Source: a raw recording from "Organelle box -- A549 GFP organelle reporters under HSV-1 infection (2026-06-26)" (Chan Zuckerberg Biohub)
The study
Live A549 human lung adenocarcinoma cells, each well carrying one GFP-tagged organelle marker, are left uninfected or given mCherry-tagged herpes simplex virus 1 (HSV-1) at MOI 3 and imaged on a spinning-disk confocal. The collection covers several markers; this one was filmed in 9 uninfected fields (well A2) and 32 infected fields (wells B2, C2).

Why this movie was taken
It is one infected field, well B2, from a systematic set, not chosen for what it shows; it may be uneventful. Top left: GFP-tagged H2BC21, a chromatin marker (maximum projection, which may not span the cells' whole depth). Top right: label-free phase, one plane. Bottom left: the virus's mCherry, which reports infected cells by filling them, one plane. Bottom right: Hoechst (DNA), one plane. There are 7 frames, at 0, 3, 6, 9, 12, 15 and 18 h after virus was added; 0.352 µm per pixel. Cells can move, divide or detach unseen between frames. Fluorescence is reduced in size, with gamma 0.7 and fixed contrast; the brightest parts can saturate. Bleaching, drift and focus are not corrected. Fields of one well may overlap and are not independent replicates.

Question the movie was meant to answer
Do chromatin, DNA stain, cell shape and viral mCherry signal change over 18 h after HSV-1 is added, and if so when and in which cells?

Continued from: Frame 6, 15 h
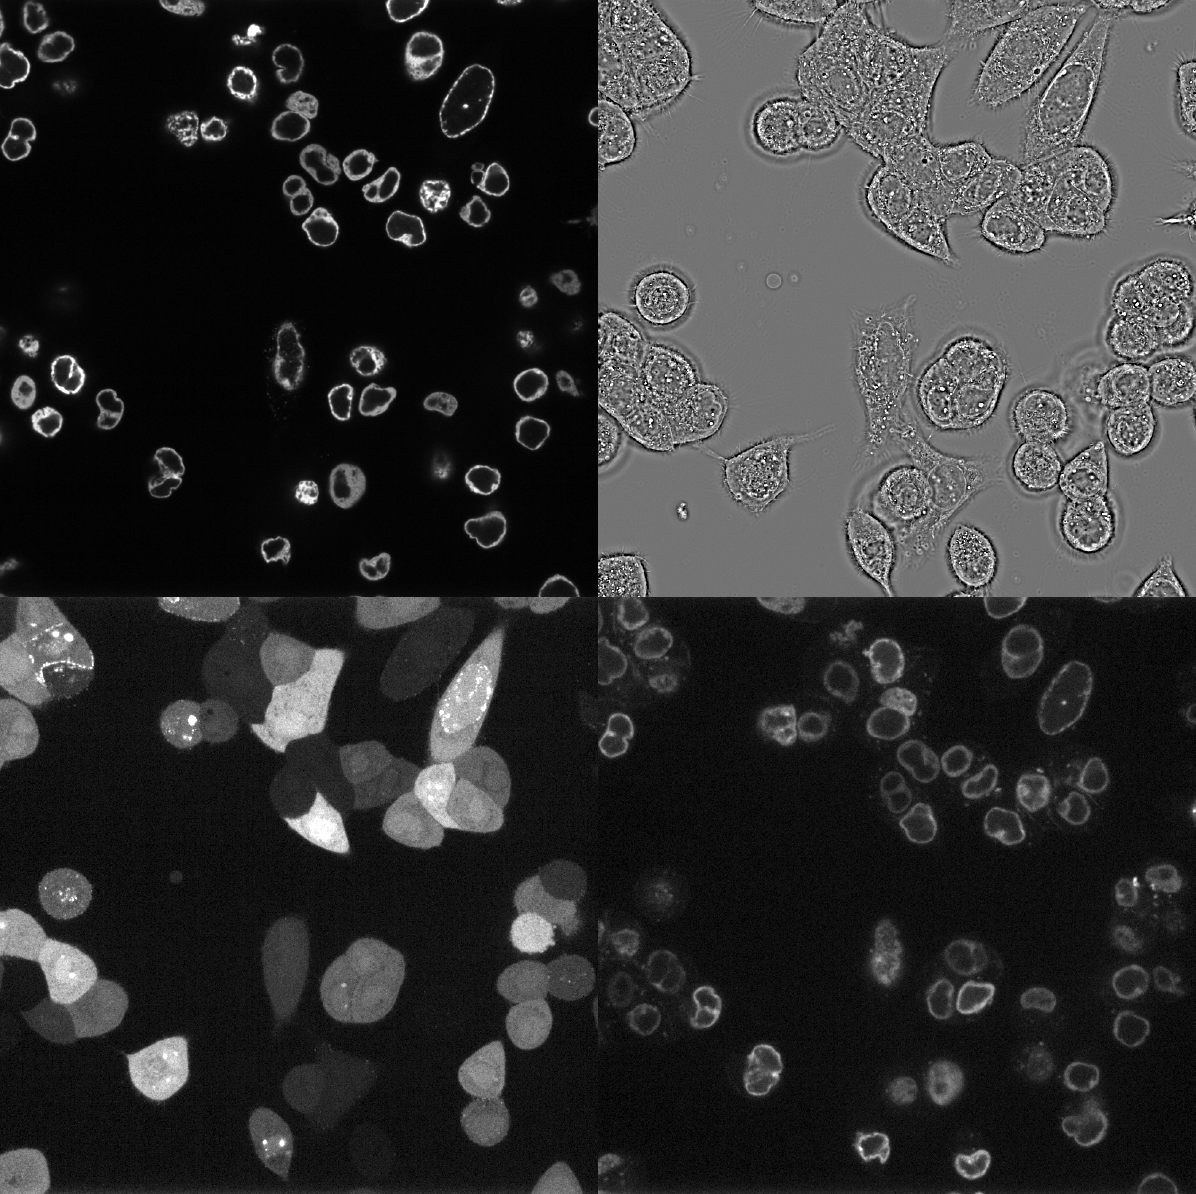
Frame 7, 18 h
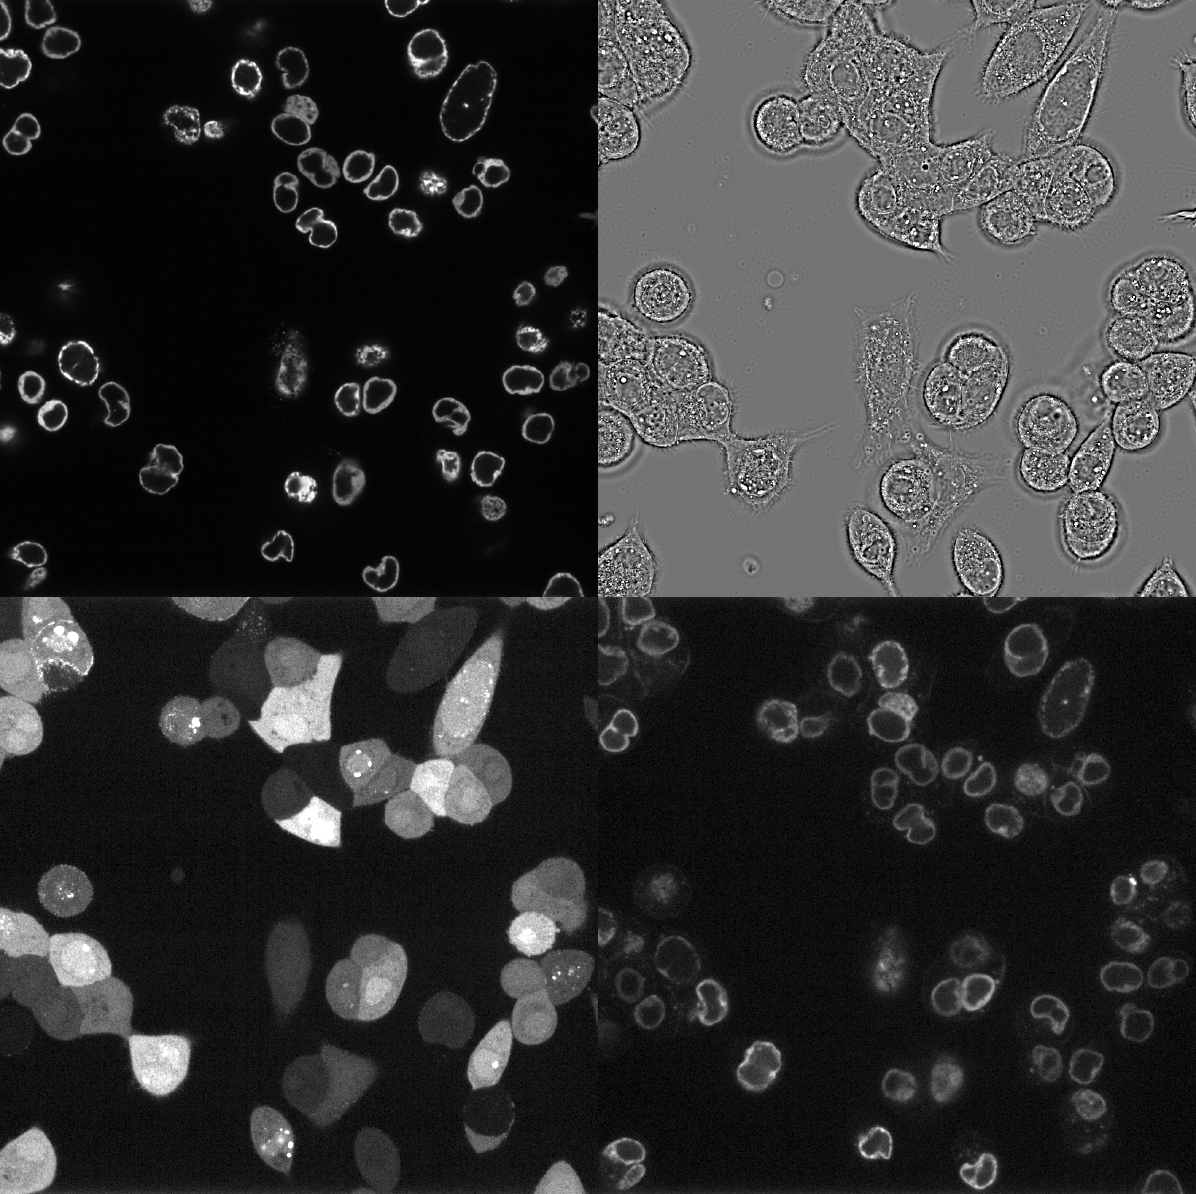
Infection is near-complete in this field as the last slow cells convert. A lower-right cell whose nucleus was still mostly filled and mCherry-dark at 15 h now has a rimmed void and dim mCherry. The flat lower-centre cell has brightened clearly, confirming late infection or expression. In the central cluster the once-dark cell has overtaken its two neighbours to become the brightest, with sharp borders, so late onset does not limit final expression and fusion did not equalise these cells.

The cluster's upper nucleus and another near the right-hand group now look like coarse clumps rather than rims. Nuclear collapse is possible, but a rounded lower-right cell shows the reverse, its clumped nucleus becoming a voided ring again, so focus or a grazing section could explain some of this.

The long nucleus has enlarged further, to about 425 µm², and its mCherry puncta are smaller and no longer concentrated at the edge; puncta have appeared at a nuclear edge in the central strand. The upper-left junctional line persists but is more granular along its lower stretch, while large mCherry masses now overlie that cell's nucleus. At lower right, a dim round area with its own nucleus and a border of puncta covers most of a positive cell, more probably an overlying cell than leakage. Nuclear number has held since 15 h and most cells remain attached, so widespread lysis has not occurred.

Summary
HSV-1 delivers its genome to the nucleus, where, as known from other work, viral replication compartments grow, merge and push host chromatin to the nuclear edge [PMC6832731]. At 0 h these A549 cells were spread, with mottled H2B-GFP and Hoechst and no mCherry. By 3 h many had contracted, one nucleus was a chromatin rim and a second held two large voids. About ten cells were clearly mCherry-positive at 6 h, more than thirty at 9 h and nearly all by 15–18 h, including the flat lower-centre cell, which converted at 15 h. Most became voided or rimmed; the long nucleus went from several voids to one and enlarged from about 285 to 425 µm² between 6 and 18 h. Many cells rounded and clustered, but most stayed attached. Some rims looked coarsely clumped by 15–18 h, from nuclear collapse or from optical sectioning. Void formation with rising mCherry fits viral replication, although no viral DNA or replication protein was labelled.

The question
This movie answers the question largely yes. Chromatin and Hoechst patterns change together, from mottled to voided to rimmed: in two nuclei by 3 h, several by 6 h, most by 15–18 h. mCherry is convincing from 6 h and rises through 18 h. Some nuclei were voided while mCherry was at background or only a faint haze, although reporter sensitivity could create that lag. Cells contract by 3 h, before most infection is visible. Two uninfected fields show the contrast: over 18 h they gained no mCherry or chromatin rims, kept spreading, and had dividing cells and rising nuclear numbers (39 to 52, 47 to 60), while this field showed no mitotic figure. Mean nuclear H2B-GFP roughly halved here and stayed near its starting level there, partly because voids dilute it. Hoechst dimmed in both, so its dimming is not specific to infection. Contraction is therefore associated with infected wells, though mock handling is not documented. Three-hour gaps limit timing and tracking.

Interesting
1. Chromatin displacement and reporter level are poorly coupled. The neighbour of the long-nucleus cell is rimmed but dim at 18 h, and one rounded lower-right cell, voided at 9 h, stays at background mCherry, beside very bright cells. Yet the last cell of the central cluster to turn on became its brightest. Late infection or restricted viral expression could explain the dim cells. The mismatch is clear, its cause is not. Staining ICP8 and early and late viral proteins after live imaging would test it.

2. mCherry puncta reorganise: a few large spots became about twenty, over half near the long nucleus's edge, by 15 h and dispersed by 18 h. An upper-left junctional line formed by 12 h and persisted, while large masses grew over that cell's nucleus. They could be viral assemblies or reporter aggregates. The changes are visible, their identity is uncertain. Faster imaging, capsid and glycoprotein staining, and electron microscopy would distinguish these.

3. An elongated cell left of the central cluster has faint H2B-GFP specks outside its nucleus from 12 h; the nucleus is voided at 12 h, mostly rimmed at 15 h and ragged at 18 h. Envelope rupture, chromatin fragments or leakage are possible, but confidence is low because focus or projection could contribute. Lamin labelling, a nuclear-import reporter and full z-stacks would test it.

